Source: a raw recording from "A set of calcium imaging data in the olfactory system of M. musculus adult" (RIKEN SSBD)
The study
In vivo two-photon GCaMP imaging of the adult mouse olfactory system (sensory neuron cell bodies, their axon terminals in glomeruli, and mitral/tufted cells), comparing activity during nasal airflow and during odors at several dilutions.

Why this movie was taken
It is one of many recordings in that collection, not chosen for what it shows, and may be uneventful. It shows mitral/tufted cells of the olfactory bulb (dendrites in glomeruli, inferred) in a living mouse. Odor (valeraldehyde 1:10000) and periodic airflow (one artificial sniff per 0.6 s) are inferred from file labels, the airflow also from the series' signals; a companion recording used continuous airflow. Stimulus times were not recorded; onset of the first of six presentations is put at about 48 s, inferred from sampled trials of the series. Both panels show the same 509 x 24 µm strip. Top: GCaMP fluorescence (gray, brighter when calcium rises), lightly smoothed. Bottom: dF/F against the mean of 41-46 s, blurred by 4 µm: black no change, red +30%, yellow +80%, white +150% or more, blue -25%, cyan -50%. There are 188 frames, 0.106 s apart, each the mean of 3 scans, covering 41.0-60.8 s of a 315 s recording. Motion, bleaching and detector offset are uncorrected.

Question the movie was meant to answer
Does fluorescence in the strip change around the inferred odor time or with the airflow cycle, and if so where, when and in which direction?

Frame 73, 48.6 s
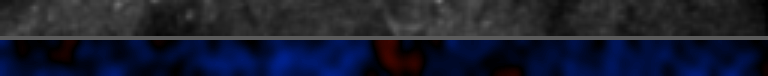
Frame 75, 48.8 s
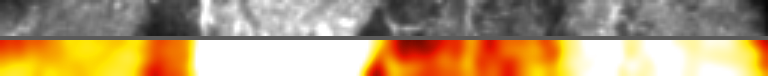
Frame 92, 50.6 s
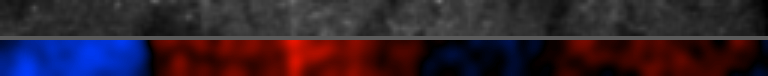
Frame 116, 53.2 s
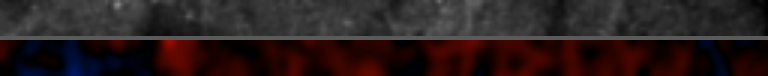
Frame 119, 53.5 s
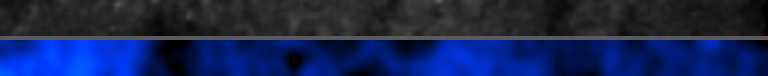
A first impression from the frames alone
The second odor burst ends much earlier in the end tufts and the next airflow peak is missing. The frames show the end tufts falling from about +84% at 49.5 to 49.6 s to about -15% at 50.0 s, while the neuropil beside the wide gap is still near +80%. They stay near -10% when an airflow peak is due and reach about -30% at 50.5 s. Indicator decay should approach baseline, not cross it, so input or excitability was probably cut off. This fast step may have a different cause from the slower deficit after it.

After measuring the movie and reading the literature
One glomerular patch dips below baseline after odor
In both recordings of one strip of mouse olfactory bulb, the left-hand patch of dendrites loses its odor-evoked calcium signal more completely than its neighbours and briefly dips below its resting level, with pulsed as well as steady airflow.

What cannot be tested comes first: each movie holds one odor presentation in the same field, and there is no receptor-terminal signal, weaker dilution or stimulus trace. The cause of what follows is therefore open.

In this strip of mitral/tufted dendrites an odor drives two bursts 0.6 s apart. The first reader noticed that the left patch leaves the second burst sooner than the two strongest patches, falls below baseline and lacks the next airflow peak. The fall is there: +84% at 49.58 s, -12% at 50.0 s, -27% at 50.53 s, with the strong patches at +73 and +59% at 50.0 s. The dip repeats in 2 of 2 movies. Averaged over a sniff cycle it reaches -29 with pulsed air and -27 with steady air, outside the pre-odor range in both.

Several details go against the original wording. With pulsed air, half-decay is the same in the left, strong and central patches, so the difference is in the tail and the level reached. The left patch falls equally fast between the bursts, so the second is not special. The airflow peak is weakened, a 20-point bump instead of 36-67.

My first explanation for the weak peak, a normal sniff riding on an undershoot, is only partly right. After subtracting the steady-air trace, the sniff waveform remains at 0.59 of its usual size, below every pre-odor window but within the range of later ones. Some airflow response is really lost.

The dip is also not perfectly exclusive. The central patch sags slightly below its range about a second later, and all the larger patches are low after 53 s, which may be drift or bleaching.

Could the processing have made it? Averaging three scans, 4 µm blur and light smoothing can soften edges and timing by about a tenth of a second but cannot turn a positive patch negative. The uncorrected offset shrinks colour-panel values. The choice of a 41-46 s baseline sets zero, but the dip also exceeds the range up to 48 s. Clipping affects only the middle patch. Blur between patches could prolong the central one. Motion is at most half a display pixel, although the fine pattern correlates slightly less than in equally dim frames.

Indicator saturation probably prolongs the strong patches and a third airflow-linked burst prolongs the right one; neither takes the left patch below rest. I infer a temporary loss of net drive or excitability there. The nearest paper opened (PMC8059884) already reports glomerulus-specific time courses and suppression with reduced glutamate. What is left is one further example. The probable source, Iwata et al. 2017, could not be read.

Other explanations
1. Indicator nonlinearity prolongs the strongly responding M and Rt (contributes, about 60%; sole cause, about 10%). C has L's first peak (168 vs 171%) and a smaller second one (110 vs 160%), yet is +28% at 50.0 s. C may contain blurred light from M and Rt, so this control is imperfect.

2. Extra drive in a third airflow cycle prolongs Rt (bump of 100 points at 50.21 s; fitted gain 2.3-2.7). Contributes to the contrast, about 50%; does not give L's undershoot in steady air.

3. Reduced receptor input (adaptation or receptor inhibition) rather than bulbar inhibition or an intrinsic afterhyperpolarisation: about 40% as mechanism; not testable here.

4. Motion or focus: under 5%. Shifts at most 0.5 px; structure correlation 0.89-0.90, a little below matched dim frames (0.96), so a slight change in pattern is not excluded.

5. Blood volume, bleaching or detector drift: under 5% for the fast step, restricted to L; likely to contribute to the later sag shared by all territories (inference).

6. Airflow phase deepens the minimum in the pulsed movie, but the cycle-long means and the steady movie show the dip without it.

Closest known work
Nearest: PMC8059884 (passages opened). Glutamate and MT calcium imaged in the same glomeruli: rapid and slow returns to baseline differ between glomeruli for one odor, and MT suppression was sparse and often came with glutamate below baseline. Same: glomerulus-specific time courses and suppression. Differs: it measures the input. Left as new: only this instance, excitation followed by a dip in one patch under both pulsed and steady air; not found in the passages read.

PMC6597857 (passages opened): artificial inhalation at 0.25 Hz with GCaMP6f; suppression in 9% of MC-odor and 2% of sTC-odor responses, also with clean air. Same: artificial inhalation and suppression. Differs: slow single inhalations, mostly single cells.

PMC7378796 (passages opened): sniff-locking in GCaMP6f, decay about 150 ms quoted; the indicator here is not recorded.

PMC3610170 (passages opened): responses predicted by summing sniff-triggered averages, similar in spirit to the additive test.

PMC8127944 (passages opened): glomerular tracking of plumes; no such dip in the passages read.

PMC6397952 (passages opened): subset of M/T cells responding to concentration decrements; spikes, different stimulus.

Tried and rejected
Clipping as cause of the contrast: M with never-saturated pixels still has trough/peak 0.62. Motion or focus: checks negative, with the small caveat above. Truly missing sniff peak: bump of 20 points, fitted gain 0.59, not 0. Fully normal sniff on an undershoot: also rejected, gain is below the pre-odor range. Special event at burst two: same fast fall after burst one. Half-decay as evidence of early ending in the pulsed movie: equal. The additive model fails in Rt (misses up to 78 points) and fits poorly in M and gap.

